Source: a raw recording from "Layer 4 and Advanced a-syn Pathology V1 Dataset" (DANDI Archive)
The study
Alpha-synuclein preformed fibrils, which seed Lewy-like aggregates, were injected into mouse primary visual cortex (V1). Neuronal calcium was then imaged in vivo, in layer 4 at 3-6 months after injection and in other mice at a later stage of pathology.

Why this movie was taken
It is one of many recordings collected to follow V1 activity; this one is a spontaneous run 3 months after injection, not one of the visual stimulation runs. The file does not say whether this live Scnn1a-Cre:GCaMP8s mouse received fibrils or was a control. Two-photon imaging shows GCaMP8s, targeted mainly to layer 4 excitatory neurons; it brightens when they fire and does not label aggregates. Left: fluorescence, fixed contrast. Right: same field, dF/F above each pixel's 30th percentile in the clip, black 0% to white +59%; fine speckle is noise, embossed edges are tissue motion. The clip is 150 frames, 0.4 s apart (0-59.6 s), each averaging 4 raw frames taken at 10 Hz, so faster changes are blurred. It is an excerpt (raw frames 297-896 of 3000), downsized, smoothed and rigidly aligned; bleaching is not corrected. Spatial scale and depth are not recorded; the view may be rotated or mirrored.

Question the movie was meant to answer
Which cells in this V1 field, if any, change in calcium signal during a spontaneous run, when, and are changes isolated or shared?

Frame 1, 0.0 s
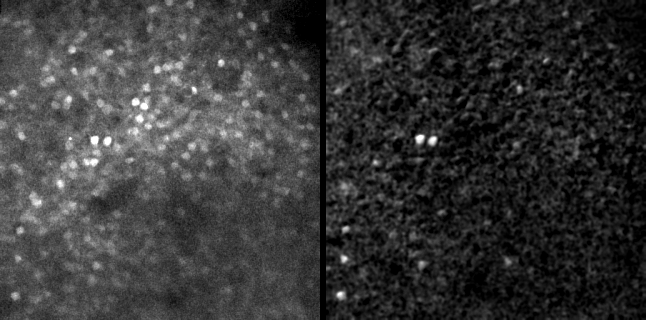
The excitatory neurons of mouse V1, mainly in layer 4, are seen here as a few hundred cell bodies in a hazy neuropil of dendrites and axons. In other work, layer 4 cells receive visual drive from the thalamus, excite one another and pass activity to other layers, with local inhibition keeping firing sparse. Spikes open voltage-gated calcium channels, and GCaMP8s reports the calcium that enters and fades as it is cleared. Because this is a spontaneous run, activity probably reflects ongoing thalamic and cortical input and behavioural state. The test is whether cells fire alone or together; fibril treatment is unknown and aggregates are unlabelled.

At the start, the network is mostly quiet, with a few cells active. Two neighbouring somata are far above their own baselines, so both have probably just fired or are still firing; their onset precedes the clip, so shared input cannot be told from coincidence. A few scattered cells, including three near one edge of the field, are also raised. Many other bright somata, such as the cluster near the pair, barely register in dF/F: their brightness probably reflects indicator expression or steady resting calcium rather than a current transient. The dim patches may be vessels or regions with few labelled cells.

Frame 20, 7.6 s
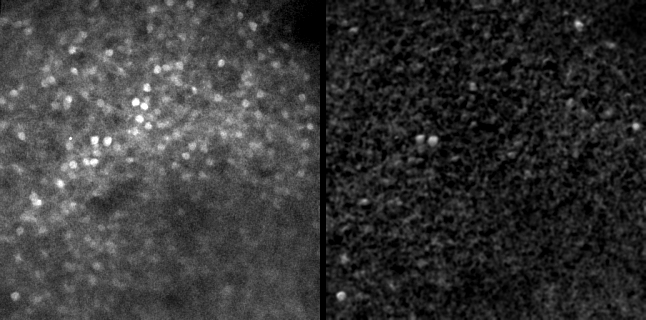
The network fires sparsely, with different cells taking turns while the neuropil around them rises and falls together. The two neighbouring neurons stay high through 2.4 s, then separate: by 4.0 s one has returned almost to baseline while the other stays partly raised, and by 7.6 s the first has climbed again. They probably share some input, but their spiking is not locked together. GCaMP8s usually decays within about a second in other work, so the early plateau probably reflects repeated spikes, with calcium clearance showing once firing slows.

The three edge cells also fade after 2.4 s at different rates, and one is clearly raised again at 7.6 s. Neuropil signal rises about 14% across the whole field at 0.4 s and again at 4.4 s, then drains below baseline by 6.8 s. A single neuron flares with the second rise, stays intense from 4.4 to 5.6 s and fades by 7.6 s, as expected of a short burst; several others, including two adjacent cells, are up by 5.2 s. That overlap suggests weak shared drive reaching a few cells, though chance is possible. By 7.6 s two distant cells near the field's margin have become active instead.

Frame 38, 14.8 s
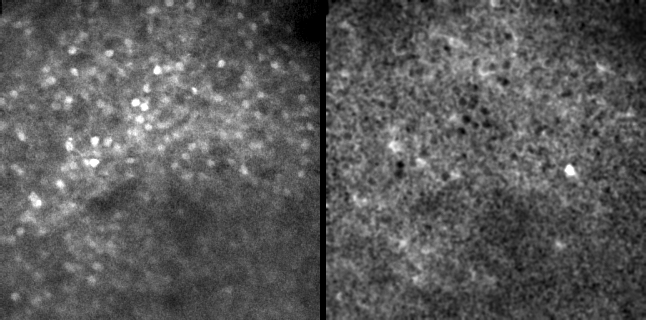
The V1 network first falls nearly silent, then shows a sudden field-wide change. The two neighbouring neurons fade together by 8.8 s and are close to baseline by 11.2 s, consistent with calcium clearance after firing slows. One edge cell peaks at 8.8 s and stays moderately raised through 13.6 s, probably sustained by repeated spikes, while another neuron flares briefly around 10.0 s.

Neuropil signal then climbs across the field, by about 13% at 14.4 s and 24% at 14.8 s, and by nearly the same fraction in cell-rich and cell-poor tissue. Shared input, perhaps with arousal or movement, could activate many dendrites and axons at once; in other work V1 neuropil fluctuates coherently over at least 200 micrometres (PMC5519560). Many bright somata now look dark, but they have not fallen: they stay slightly above baseline while the neuropil around them rises, so they are unrecruited rather than inhibited. The tissue has begun to shift, and a focus change may add to the effect. One strongly raised soma may have fired or moved into focus. This is a candidate shared event, not yet proof of synchronous spiking.

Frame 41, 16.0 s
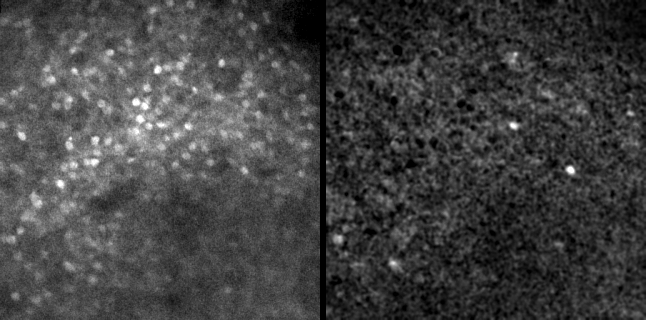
The shared signal in the V1 neuropil now recedes in steps: it peaks near 25% above baseline at 15.2 s, falls to about 14% by 15.6 s and is still about 13% up at 16.0 s. A short volley of input to many dendrites and axons, followed by calcium clearance, would fit this time course. Tissue displacement is strongest at 15.6 s, more than a second after the neuropil began to rise at 14.4 s with the cells still sharp. Displacement therefore follows the event's onset and cannot by itself have started it; movement with arousal could produce both.

Individual neurons follow different courses. The strongly raised soma stays high throughout, making sustained firing more likely than a momentary focus change. A dimmer cell near it peaks at 15.2 s and fades, while another neuron emerges by 15.6 s and strengthens by 16.0 s. Several other somata rise around 15.2 s, but the motion makes their recruitment uncertain. The neuropil event is therefore broad, while clear somatic activity remains sparse and staggered.

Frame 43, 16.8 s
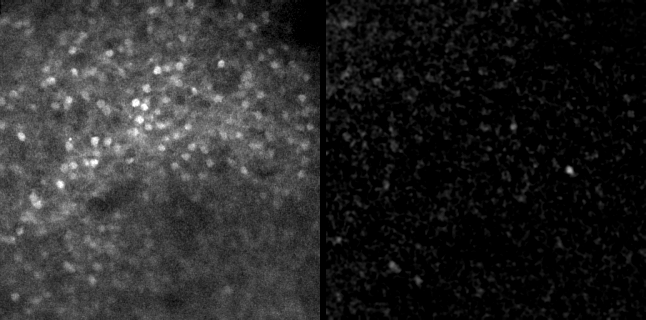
The V1 neuropil now settles from its shared event into a quiet state, and the last active neurons wind down with it. The neuropil was still moderately raised at 16.0 s; it falls at 16.4 s and by 16.8 s most of it lies at or below baseline. Calcium clearance as shared input ends would explain this. However, cell-poor tissue drops too, so returning focus or out-of-focus light may contribute, and the low level does not prove active inhibition.

The two strongest somata decay on their own schedules. One fades steadily and is barely raised by 16.8 s; the other stays high through 16.4 s before dropping, yet remains clearly raised. Longer firing or a larger calcium load could explain the difference. Near the opposite margin, one neuron fades slowly while a close neighbour appears weakly at 16.8 s, too briefly to call a transient. No second population-wide rise follows.

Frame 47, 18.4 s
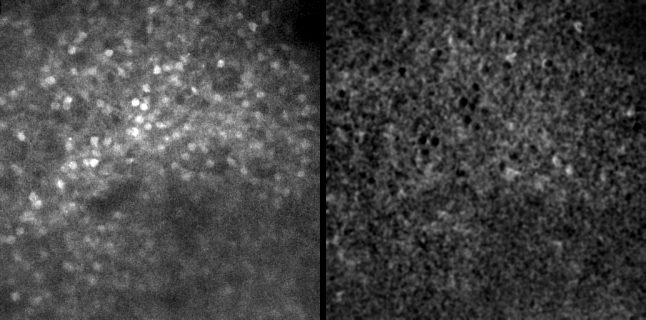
The V1 network sinks to its quietest state yet, then a second broad signal appears abruptly. The last strongly active neuron keeps fading and is only faintly raised by 18.0 s, consistent with calcium clearance after its firing stopped. The surrounding neuropil also stays near baseline.

Within one 0.4 s sample, at 18.4 s, signal rises across the neuropil to about 14% above baseline, by nearly the same fraction in the cell-rich band and in cell-poor tissue. A synchronous volley of thalamic or cortical input, perhaps tied to arousal or movement, could do this, since GCaMP8s responds quickly. Many bright somata stand out as dark, as at 14.8 s, but several of the darkest were already at baseline at 18.0 s; they stay unrecruited rather than losing calcium. Some displacement has begun and may blur them further. The fading neuron rises again alongside a neighbour and a few others, as a small set of cells responding within the broad event, though focus change leaves the fainter ones uncertain.

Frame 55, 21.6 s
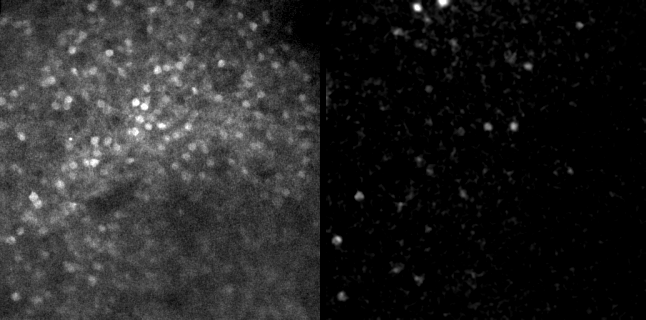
The second shared event in V1 lasts as long as the first, and a staggered group of neurons outlasts it. Neuropil signal strengthens at 18.8 s, peaks near 20% at 19.2 s, drops sharply by 20.0 s and mostly reaches or falls below baseline by 21.6 s. Tissue displacement is at its strongest in the clip from 18.8 to 19.6 s, when some bright somata really do fall to baseline, and it eases in the same 20.0 s sample as the neuropil. The two therefore cannot be separated here by timing; movement or arousal with real dendritic and axonal input remains plausible, with focus change adding to it.

One neuron flares by 19.6 s, stays strong through 21.2 s and then fades, probably reflecting repeated spikes followed by calcium clearance; it is the same cell that emerged at 15.6 s in the first event. A close neighbour rises later, clearly by 21.2 s. Two somata near one tissue margin also become strongly raised only then, about a second after the neuropil fell, and remain so at 21.6 s. The volley may have triggered them through recurrent excitation, but independent firing is also possible. Recruitment is again sparse and staggered.

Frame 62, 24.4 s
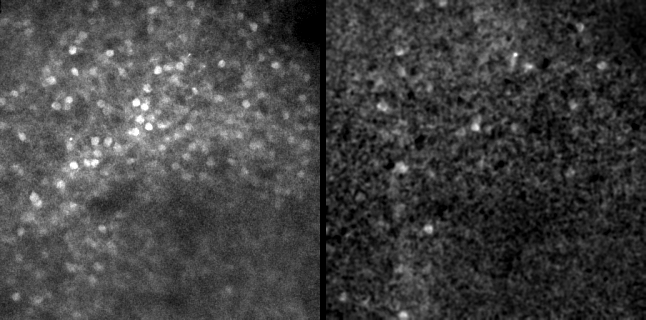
The V1 network empties into silence, then fires a third broad event that comes in two pulses. The two margin somata and the other late-active cells fade together from 21.6 s and are almost at baseline by 23.2 s, as expected when calcium is cleared after firing stops.

At 23.6 s neuropil signal rises across the field within one sample, from about 5% below baseline to 10% above it, dips at 24.0 s and climbs again to 13% at 24.4 s. Two volleys of shared input, probably tied to arousal or movement, would fit. The cells stay sharp and in place through both pulses, so these rises look much less like focus change than the earlier two.

One neuron in the cell-rich band brightens with the first pulse and stays raised through the dip, so its firing is not just neuropil spilling into it. Its ring shape fits cytosolic GCaMP8s excluded from the nucleus. A second soma also persists, while several others appear only at 24.4 s. Among these, a thin streak brightens in the same place as during the two earlier events; it is probably a dendrite or a small, narrow cell recruited each time.

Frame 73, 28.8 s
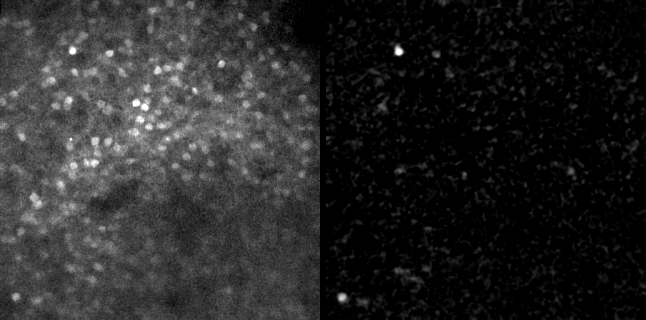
The third shared event in V1 ends unevenly, and a few neurons outlast it by several seconds. Neuropil signal falls by 25.2 s and further by 25.6 s, rebounds to about 12% across the field within one sample at 26.4 s, rises again to 11% for a single sample at 28.4 s, and drops below baseline at 28.8 s. The cells stay sharp during both rebounds, so further brief volleys of shared input explain them better than lost focus.

One neuron, moderately raised at 24.4 s, is intensely bright by 24.8 s and remains so at 28.8 s. Such a plateau probably reflects repeated spikes that keep reloading calcium faster than it is cleared; its close neighbour is only modestly raised. An edge cell, the one nearest the field's corner that was active at the start, climbs by 25.6 s and also persists. Both hold as the neuropil darkens, so their firing is their own. Two cells on the opposite side brighten with the first rebound; one is nearly gone by 27.2 s. The thin streak of 24.4 s fades by 25.2 s, the course expected of a short calcium transient, since the tissue did not move between those samples.

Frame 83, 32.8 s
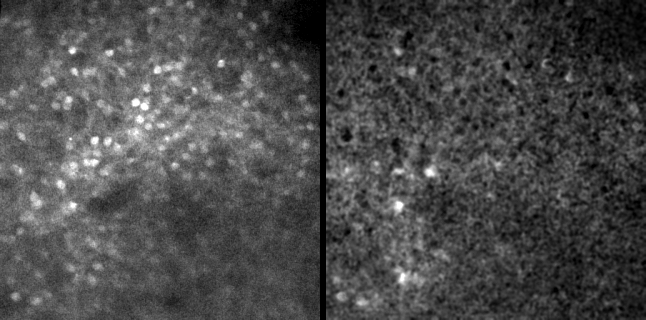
V1 activity now shifts to another part of the field, where a small local group of neurons is recruited as the earlier firing ends. The long-firing neuron stays intense through 30.4 s and then declines unevenly until it is only modestly raised at 32.8 s; the edge cell fades too. Slowing spikes and calcium clearance would explain both.

Neuropil signal rises broadly by 30.0 s, and a neuron beside the cell-poor dark patch brightens with it. By 30.8 s, several somata in the same region are raised, amid neuropil that is about 14% up there but only about 5% up elsewhere. One of them is brief, but the others persist at 32.0 s when the neuropil is nearly dark, so their signal is not just neuropil spillover. Shared local input or recurrent excitation probably links them, although onsets are staggered.

By 32.8 s another strong field-wide rise has begun, strongest again around this group, whose neuron beside the dark patch brightens further, with one more soma newly bright. Dark spots mark resting somata that were already at baseline and do not join in, so they say little about displacement.

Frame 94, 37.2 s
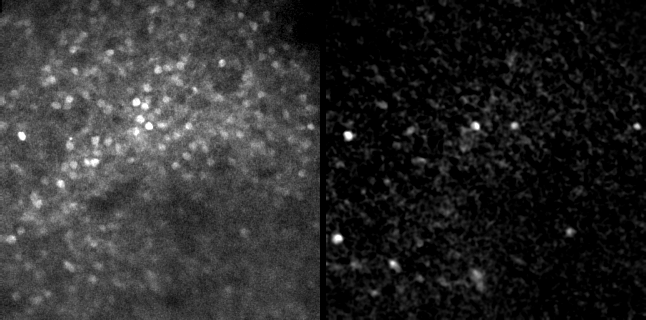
The V1 network partly quiets, then produces its clearest shared recruitment so far: a scattered set of neurons becomes active during one broad neuropil event. The soma newly bright at 32.8 s stays bright at 33.2 s and is weak by 33.6 s, as a short burst would be, and the local group near the dark patch fades by 34.4 s.

Neuropil signal jumps to about 22% above baseline within one sample at 34.8 s, strongest on one side of the cell-rich band, with one soma already bright, and peaks near 24% at 36.0 s. By 35.6 s several widely separated neurons, including one at each of two opposite margins, are bright together. A volley of shared input that drives dendrites first and brings only some cells to spike threshold would fit this order. More cells join by 36.4 s, perhaps through recurrent excitation.

By 37.2 s the neuropil is dark, but many of these somata remain compact and raised, so their signal is not spillover. The tissue is still displaced then, so displacement alone does not brighten the neuropil. Two other somata have faded, while one edge cell, faint at 36.4 s, is now intense. Recruitment is shared but still selective and staggered.

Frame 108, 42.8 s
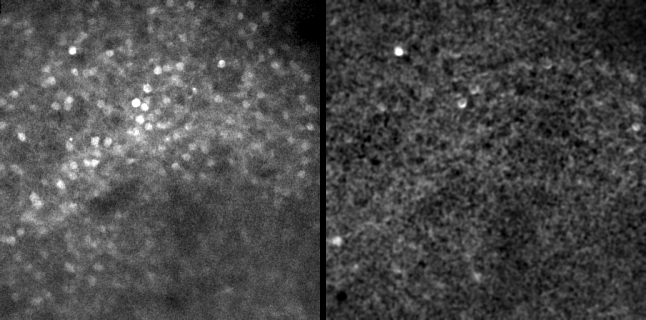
The V1 network falls silent, then one neuron fires strongly through a series of weaker neuropil pulses. Most of the cells recruited at 37.2 s fade by 38.0 s; one edge cell lasts longest and is only faint by 39.2 s, consistent with calcium clearance as firing stops.

Neuropil signal returns at 40.0 s, somewhat stronger on one side of the field, falls back to baseline at 40.4 s, reappears mainly on the opposite side at 40.8 s and covers the whole field at 41.2 s. The silent sample between them suggests separate inputs with different reach more than one wave crossing V1. On the later side, one soma goes from modestly raised to intense between 40.4 and 40.8 s; it is the neuron that fired from 24.8 to 30.4 s. It holds through 42.0 s, when the neuropil is dark, so its firing is its own and probably repeated. Several cells in the central cluster rise only modestly.

At 42.8 s another field-wide rise begins, to about 16%, with the cells still sharp. Two margin cells brighten with it, and a thin process leading from one of them brightens too, probably its dendrite. The dark spot near the corner is the edge cell that was active earlier: it has been silent for seconds and shows only because the neuropil around it has risen.

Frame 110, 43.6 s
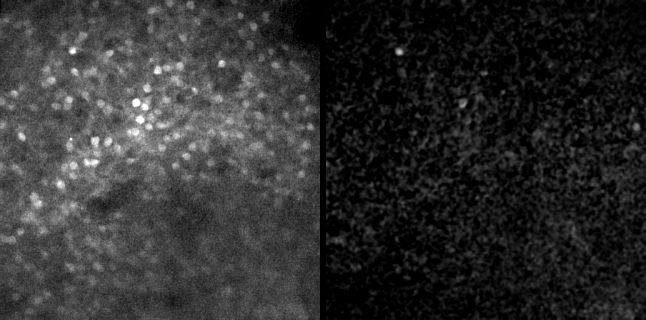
The V1 network ends this shared event within about a second, leaving a few neurons briefly active above a quiet neuropil. Neuropil signal drops across the field from about 16% to 7% by 43.2 s and 4% by 43.6 s, close to its usual level, consistent with a brief volley of input followed by calcium clearance.

The two margin cells stay compact and raised at 43.2 s as the neuropil darkens, which strengthens the case that both really fired. A few dimmer somata in the sparser region near one of them also stand out then. By 43.6 s these and the nearer margin cell are almost gone, while the other margin cell remains faint. The most strongly raised neuron dims steadily but persists, probably because it fired longer or carried a larger calcium load.

Several cells vanishing in one sample could mean that short bursts ended together. The tissue stays in place and sharp across these samples, so displacement is unlikely to explain the loss. One central soma keeps a crescent-shaped rise, which may be calcium signal in the cytoplasm around an unlabelled nucleus.

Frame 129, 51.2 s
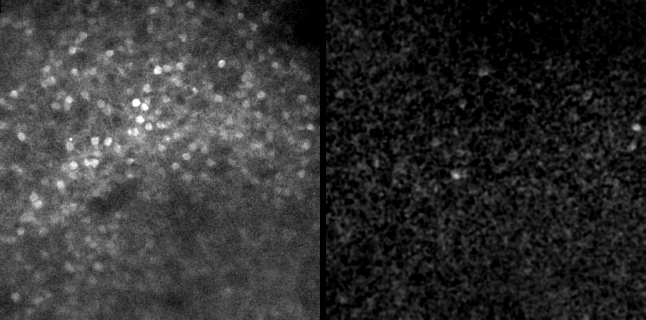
The V1 network passes through another broad event that recruits several neurons, falls into near-silence, then restarts with small groups. The neuron that had been fading since 43.6 s is intense again at 45.6 s, probably from renewed firing, as neuropil signal climbs to about 15% across the field at 46.0 s. At 46.4 s a central neuron flares and an edge cell is strongly raised, with several weaker somata elsewhere and the thin streak seen in earlier events. The cells stay sharp and in place, so this event is mostly activity rather than displacement.

By 47.2 s almost the whole field is below baseline and the renewed neuron is nearly gone, consistent with calcium clearance; a few other somata stay weakly raised. The edge cell flares again at 48.4 s. At 48.8 s two neurons in the sparser region near one margin are active amid locally brighter neuropil, which suggests local shared input. They fade by 50.0 s as another neuron, at the edge of the cell-rich band, takes over. It persists at 51.2 s, after the edge cell has flared yet again at 50.8 s over dark neuropil; a weaker neighbour joins it. After 47 s, activity is passing between separate cells with little evidence of synchronous firing.

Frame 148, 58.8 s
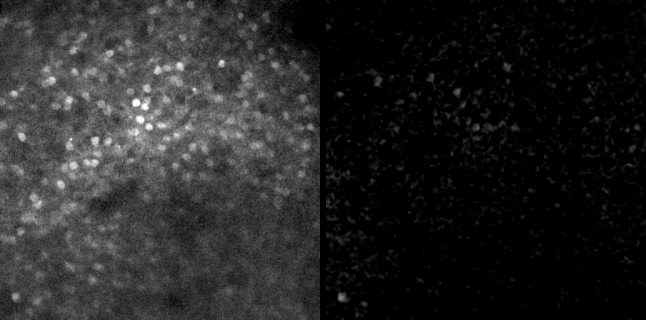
The V1 network hands firing from cell to cell, through one brief shared rise and then a stronger one. The neuron at the edge of the cell-rich band is quiet by 52.4 s and the distant edge cell by 53.6 s. At 53.6 s a neuron near another margin flares as neuropil signal jumps from below baseline, most around that neuron; by 54.0 s the rise reaches about 9% field-wide with some tissue displacement, and a second neuron joins. The neuropil collapses below baseline at 54.4 s, while the first neuron stays bright and is faint only by 55.2 s, consistent with a short burst and calcium clearance. It therefore really fired, but not in isolation.

The second neuron is raised again through 56.4 s, when the corner neuron active early in the clip rises too and strengthens by 56.8 s, while the neuropil stays at or below baseline. Both therefore fire before the field-wide rise at 57.6 s, probably on cell-specific or local input. The corner neuron is stronger during that event, so shared drive may add spikes, although displacement returns then.

By 58.8 s the neuropil is dark and the corner neuron weaker but persistent. Several central somata are faintly raised with angular outlines, so their recruitment is uncertain. V1 thus shows cell-specific firing alongside repeated broad events.

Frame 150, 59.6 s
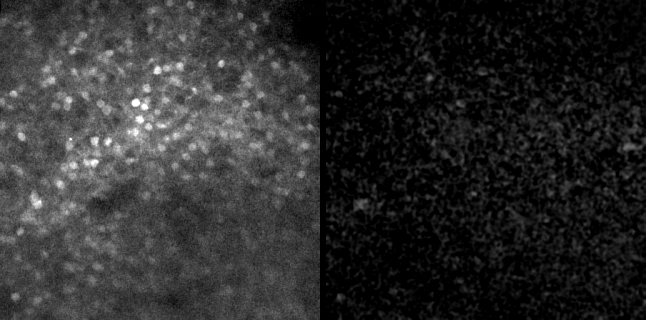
The V1 network ends the clip with a weak regional rise in neuropil signal as the last persistent neuron winds down. The corner neuron dims at 59.2 s and is almost at baseline by 59.6 s, as expected when firing stops and calcium is cleared. The faint, angular central somata have mostly lost their signal by 59.2 s, so their recruitment remains unproven.

Neuropil rises at 59.2 s mainly on one side, including cell-poor tissue, then spreads more evenly by 59.6 s. Weak input reaching one region first could explain this, but the change is small and a slight focus shift could contribute. One soma in the cell-rich band is raised only at 59.2 s. By 59.6 s a different soma or close pair farther along the band and a cell at the opposite margin are modestly raised. The clip ends before their persistence can be tested.

Across the minute, activity is mostly sparse and staggered, with repeated shared neuropil events that recruit few somata clearly. Without treatment identity, none of this can be attributed to alpha-synuclein.

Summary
V1 excitatory neurons, mainly in layer 4, combine thalamic and local cortical input. When they spike, calcium enters and GCaMP8s brightens, then fades as calcium is cleared. Over this minute, firing was sparse and passed between cells. Two neighbouring neurons were active from the start, briefly diverged, and faded by 8.8-11.2 s. Broad neuropil rises recurred, by similar fractions in cell-rich and cell-poor tissue. The largest began at 14.4, 18.4 and 34.8 s, reached 20-25% and lasted one to two seconds; rises of roughly 10-17% came at 0.4, 4.4, 23.6-24.4, 26.4, 28.4, 30.0, 32.8, 40.0, 41.2, 42.8, 46.0, 54.0 and 57.6 s. Shared input, perhaps linked to arousal, may drive them; the largest coincided with tissue displacement, several smaller ones did not. Selected neurons outlasted them: one stayed intense from 24.8 to 30.4 s and was strongly active again at 40.8-43.2 and 45.6-46.0 s. The widest somatic recruitment came at 34.8-37.2 s. Single cells and small groups also fired without a broad event, and the clip ended with a weak regional rise.

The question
The movie answers this partly. Some neurons clearly change, and both isolated and shared changes occur. Isolated firing is clearest at 56.4-57.2 s, when a corner neuron rises while the neuropil stays near or below baseline, at 50.8 s in an edge cell, and in cells still raised over dark neuropil at 16.8 and 28.8 s. The flare at 53.6 s is not isolated: neuropil rises with it. Local sharing appears in the neighbouring pair at 0.0 s and the small group at 30.8-32.0 s. The best case for wider sharing is 35.6-37.2 s, when separated cells are raised together; 46.4 s is a smaller one. Displacement leaves the neural share of the rises at 14.8, 18.4-19.6, 34.8-36.4 and 57.6 s uncertain, but those at 23.6, 40.0, 42.8 and 46.0 s come with the tissue steady. Dark somata during these rises are mostly resting cells outshone by neuropil. The 0.4 s sampling hides spike order. Fibril effects cannot be judged: nine months after fibrils were injected into the striatum, other work found more spontaneous activity and synchrony in layer 2/3 of somatosensory cortex (PMC8643497), but this animal's treatment is unknown and there is no matched comparison.

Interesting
1. Broad neuropil rises and displacement often coincide but come apart both ways: rises without displacement (40.0, 46.0 s) and displacement without a rise (37.2 s). At 14.4 s the neuropil rose before the tissue moved most. Rises of up to 16-23% also occur in three other spontaneous runs, two of them from other mice, so they are not peculiar to this one. Movement-linked arousal could cause both, yet locomotion in darkness left most layer 2/3 and layer 4 excitatory cells unresponsive in other work (PMC5030095). I am fairly sure displacement is not the whole cause, but unsure what is. Record running and pupil size, with a calcium-insensitive red reference and fast volumetric imaging.

2. A few neurons fire repeatedly while most neighbours stay quiet: the neuron intense at 24.8-30.4 s returns at 40.8-43.2 and 45.6-46.0 s, a corner neuron is active at 0-3, 8-9, 25.6-30.4 and 56.4-58.8 s, and a third cell joins three of the broad events (16.0, 18.8-21.2 and 36.4 s). They could be unusually excitable or receive strong recurrent input. I am confident of the repeats, but not of the mechanism. Check their rates over the full recording, then use targeted patch recording; post hoc phospho-synuclein staining could test for pathology.

3. Neuropil signal is stronger on one side at 40.0 s, absent at 40.4 s and stronger on the opposite side at 40.8 s before covering the field at 41.2 s. The gap favours separate local inputs over one travelling wave. My confidence is low, because the differences are small. Faster, wider-field imaging with motion controls could test for consistent propagation.

